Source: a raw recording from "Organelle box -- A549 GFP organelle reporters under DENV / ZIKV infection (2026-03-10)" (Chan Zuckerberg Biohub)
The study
Live human lung adenocarcinoma cells (A549), each well carrying one GFP-tagged organelle marker, were imaged in 3D every 6 hours on a spinning-disk confocal, either uninfected (two replicate wells) or after Dengue or Zika virus was added.

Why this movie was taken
It is one field of many in a collection for comparing organelles and cell form across these conditions; it was not chosen for what it shows and may be uneventful. This field is from the Zika well D2. Left panel: GFP-tagged H2BC21, a marker for chromatin, as the archive's maximum projection, which may not span the cells' whole depth. Right panel: label-free phase of the same field, one plane, reconstructed from brightfield. There are only 4 frames, at 0, 6, 12 and 18 h after the first; filming began a few hours after virus was added, and the dose is not given. Scale 0.353 µm per pixel. No channel reports which cells are infected. Fluorescence is shown with gamma 0.7 and fixed contrast, so the brightest parts can saturate. Bleaching, drift and focus are not corrected. Cells can move, divide or detach unseen between frames.

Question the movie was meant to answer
Do the chromatin signal, the nuclei, and the number and form of the cells change over 18 h in a Zika-exposed well, and if so how, compared with uninfected and Dengue wells?

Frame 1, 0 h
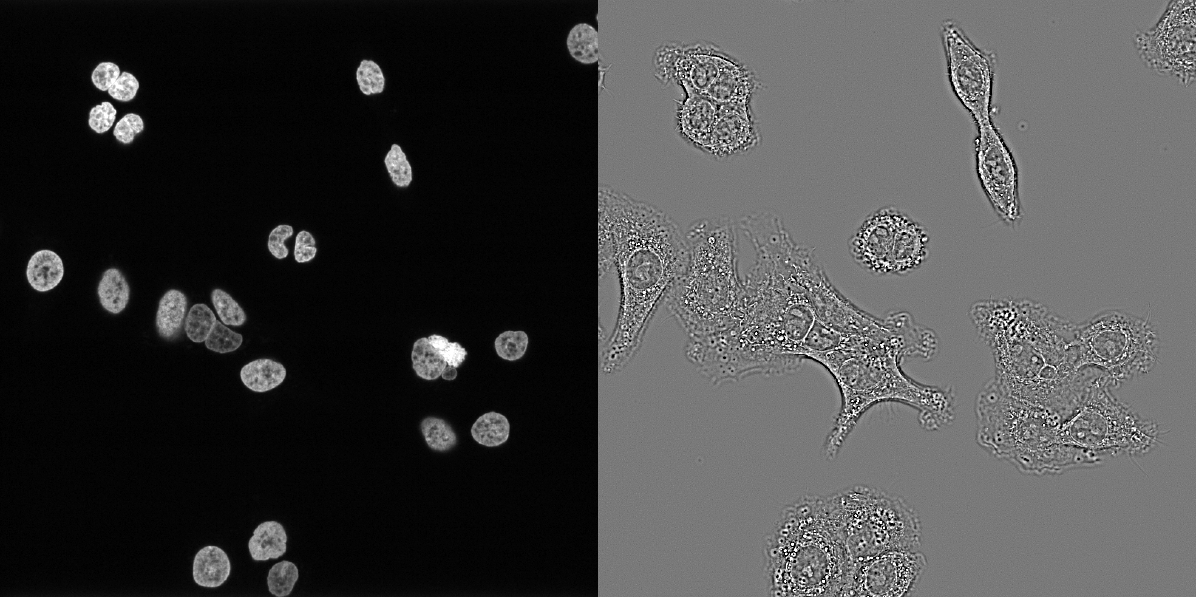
These A549 lung carcinoma cells carry GFP-H2BC21, a core histone built into nucleosomes, so the signal maps how DNA is packed, while phase shows the cell bodies. Chromatin normally stays decondensed through interphase, leaving nucleoli as dark gaps, and compacts strongly in mitosis or apoptosis. Zika's RNA replicates on ER membranes in the cytoplasm, so effects on chromatin could be indirect, through stress, cell-cycle change or death. A nuclear route is also possible: Zika's polymerase NS5 enters nuclei (PMC6953166), and in Dengue infection the capsid protein binds core histones, H2B included (PMC3164731). The experiment asks whether such effects emerge, although nothing here identifies infected cells.

The population is sparse and mostly in interphase: about two dozen smooth, round to oval nuclei show textured chromatin and nucleolar gaps, and most cells are spread in small islands with thin margins. A tapered pair joined end to end, and a compact four-cell cluster with small, bright nuclei, may be recent progeny. One rounded, granular body appears to hold two nuclei, one C-shaped and one notched, though two tightly apposed cells are possible. Zika replication vesicles can gather on one side of the A549 nucleus (PMC13288479) and might press on it, but binucleation or a recent division could also explain these shapes. In the right-hand island, a very bright, lobed chromatin body abuts a paler nucleus and a rimmed satellite about 5 µm across that resembles a micronucleus. The cell there is spread, with no mitotic rounding or shrunken corpse in phase, so the body may be a misshapen, compacted nucleus of a multinucleate cell or engulfed dead chromatin; saturation hides part of its structure.

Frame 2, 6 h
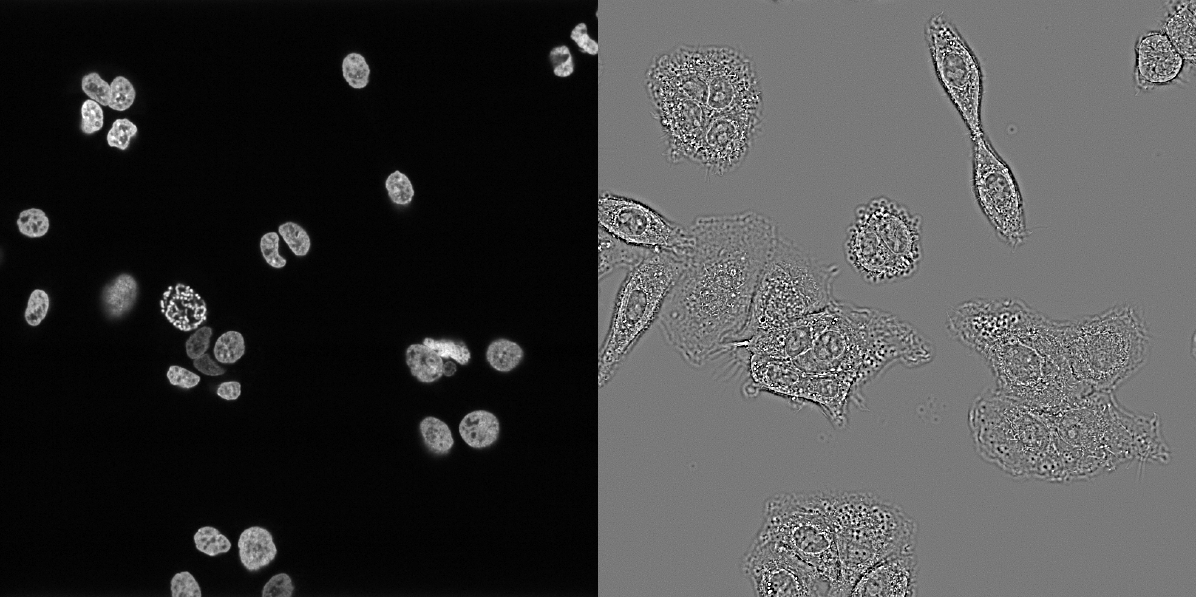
The cells are still cycling: four interphase nuclei have each apparently been replaced by a pair of smaller ones, at the left edge, at the bottom of the central island, in the bottom island and at the upper right. The left pair now sits in two tapered cells, and its two nuclei together carry about the H2B signal of the single nucleus before, as expected when one chromosome set is shared between daughters. The upper-right pair is compact and bright in rounded cells, suggesting a more recent division. In the central island, one nucleus has resolved its H2B into separate bright threads within an intact oval outline, as in late prophase, when condensin compacts chromosomes before envelope breakdown. Its even threads argue against apoptotic clumping. Zika exposure has therefore not stopped mitotic entry across this field, though dividing cells may be uninfected.

The four-cell cluster has spread and its nuclei are dimmer, consistent with post-mitotic decondensation. In the rounded binucleate body, one nucleus has lost its notch, which weakens the case for steady compression by viral membranes.

The very bright body persists, but it is elongated, has lost nearly all its saturation, and now shows darker gaps inside, while the satellite keeps its rim. Six hours makes ordinary mitosis unlikely, and the fall in brightness suggests that its chromatin is loosening or losing H2B.

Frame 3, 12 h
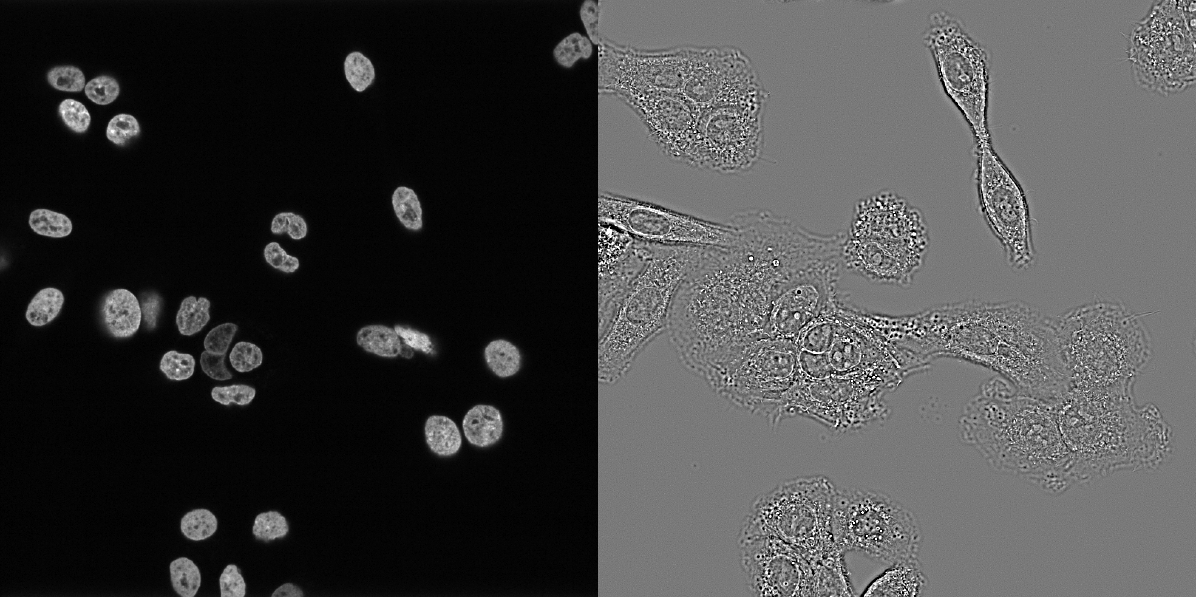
The population keeps cycling rather than collapsing. The late-prophase nucleus is gone, and its island has gained one nucleus. A smaller, notched interphase nucleus near its former site carries about half its H2B signal, which fits completed mitosis; the sister may be the out-of-focus nucleus now lying against the island's largest one, though this is unclear. In the bottom island, two smaller nuclei now replace the largest, probably another division. The upper-right pair has enlarged and dimmed as the cells flattened, as expected when daughters decondense chromatin and re-enter G1.

In the rounded binucleate body, both nuclei are now indented or bilobed. Deformation that comes and goes could reflect cytoskeletal forces or shifting membranes, and it does not identify infection. Two persistently faint nuclei in the central island both curve against a rounder, brighter neighbour, as the lower one already did at 6 h. Their weak H2B signal, still falling, probably means low reporter expression; a faint pair in a spread, apparently binucleate cell of an uninfected well looks similar, so faintness and pairing do not need the virus.

In the right-hand island, one cell has stretched to meet the central island, and the bright body and satellite have travelled with its nucleus. The body is now a smoother, elongated form with small dark gaps, and the area that is very bright has shrunk to about a third of its size at 0 h. Rapid apoptosis is unlikely; a compacted nucleus slowly opening, or engulfed chromatin slowly losing H2B, fits better.

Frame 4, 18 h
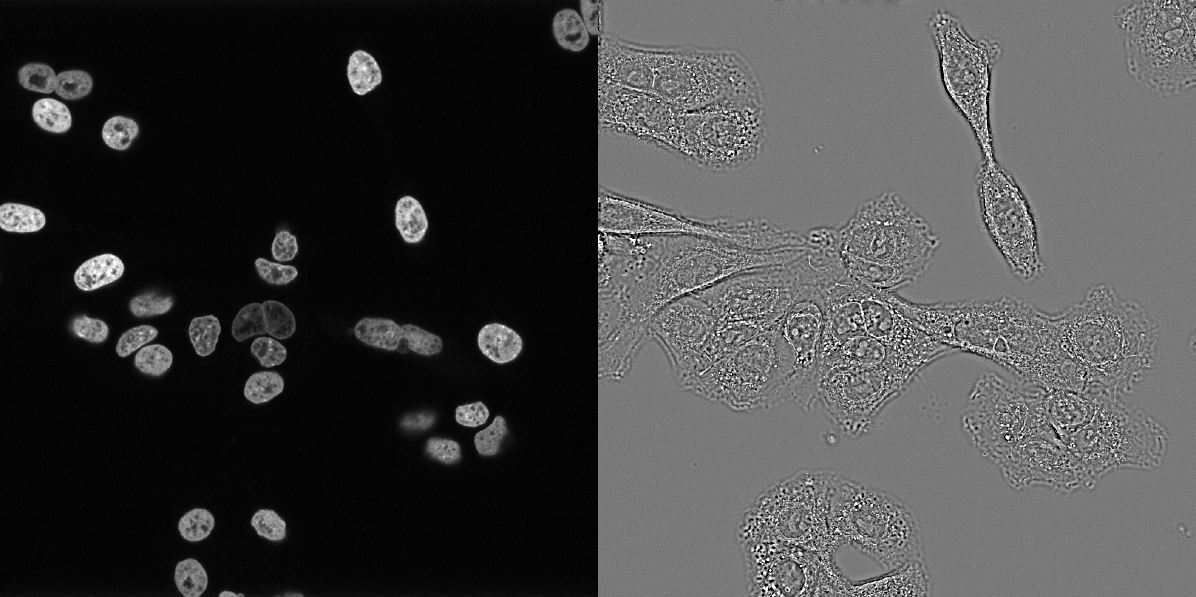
The population is still proliferating, and no wave of death is evident. In the right-hand island, two large neighbouring nuclei have apparently given way to four smaller ones. Both cells probably divided within the same six hours, as sisters still in step with each other could. The central island's largest nucleus has also gone, and smaller nuclei now cluster nearby, suggesting another division, although movement blurs the lineage. Elsewhere, nuclei have enlarged and brightened in matched pairs: the two left-hand nuclei that appeared at 6 h have each roughly doubled their summed H2B signal since 12 h, and those of the tapered pair have gained by more than half. Sisters rising together while the typical nucleus dims is consistent with H2B accumulating during DNA replication, though focus and flattening may contribute.

The binucleate body has flattened, and its bilobed nuclei are now one small oval and one crescent, so its nuclei still deform without collapsing. The two faint nuclei have become larger, rounder and fainter still, pressed together along a flat interface, perhaps within one binucleate cell.

In the right-hand island, the very bright body has reached the brightness of the nucleus beside it. It keeps its place next to that nucleus, with the fading satellite still between them, and has a smooth oval outline with nucleolus-like gaps. It is therefore probably the same body, a second nucleus whose chromatin has decondensed, rather than a corpse that was cleared and replaced. No Zika-specific chromatin change emerges here. Survival does not argue against infection either: wild-type A549 cells kept their confluency for six days of low-dose Zika infection (PMC7349056).

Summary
H2B packages DNA into nucleosomes, so GFP-H2BC21 follows chromatin as A549 cells open it in interphase, compact it for mitosis and open it again in the daughters. Zika's RNA replicates on cytoplasmic ER membranes, so chromatin effects could be indirect, although NS5 also enters nuclei (PMC6953166).

At 0 h nearly all cells were in interphase. By 6 h four nuclei had apparently been replaced by smaller pairs, and one central nucleus had resolved into prophase threads. By 12 h that nucleus was gone, with a smaller interphase nucleus nearby, another nucleus in the bottom island had been replaced by two, and the compact upper-right pair had enlarged and dimmed as its cells flattened. By 18 h two neighbouring nuclei in the right-hand island had given way to four, and the central island had probably gained one by division too. Two pairs of undivided nuclei grew brighter together, consistent with DNA replication, though focus may contribute. One rounded, apparently binucleate body kept reshaping its nuclei and then flattened. Islands spread and merged, with no wave of death-like rounding, fragmentation or loss.

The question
This movie answers partly. Cell number rose: counting the bright body and nuclei cut by the edge, but not the satellite or edge slivers, I find about 24 nuclei at 0 h, 28 at 6 h, 31 at 12 h (one of them blurred at the edge) and 33 at 18 h, which about nine divisions explain. Chromatin and nuclear size changed mainly as the cell cycle predicts. I see no progressive pyknosis or fragmentation. The median nuclear H2B signal fell by about 28%, but it also fell by about 22% in one uninfected field and 6% in another, so dimming is not specific to Zika. The two uninfected fields, another Zika field and the first 12 h of a Dengue field also gained nuclei, and mitotic figures appear in all of them. With so few fields and infection unmarked, a slower cycle or modest chromatin effect cannot be excluded. Survival is no proof of escape, since wild-type A549 cells tolerated low-dose Zika for six days, with RIG-I signalling protecting them from virus-induced death (PMC7349056).

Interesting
The very bright chromatin body dimmed steadily from 0 to 18 h, until it matched the nucleus beside it and looked like an interphase nucleus, with a micronucleus-like satellite alongside throughout. A multinucleate cell with one compacted nucleus slowly decondensing fits best; an engulfed corpse losing H2B is less likely, given its smooth outline and nucleolus-like gaps. The dimming is clear, its cause is not. Imaging every 10 minutes with lamin and lysosome markers would separate these.

Two nuclei share a rounded body, and two faint ones stay paired in the central island; both pairs bend and then change shape. Failed cytokinesis, fusion or two tightly apposed cells could make such pairs, and an uninfected field has a faint pair too. The faint crescents at 12 h might also reflect a neighbour partly enclosed by their cell. Confidence in reversible deformation is moderate, in its cause low. Membrane labelling in 3D and viral antigen staining would test this.

The tapered pair stayed joined by a thinning neck for 18 h while their nuclei moved from about 33 to 55 µm apart and, by 18 h, had enlarged. They may be sisters with delayed abscission, or simply adherent neighbours. The link is clear, its nature unknown; midbody and tubulin staining, or dye transfer, would tell.

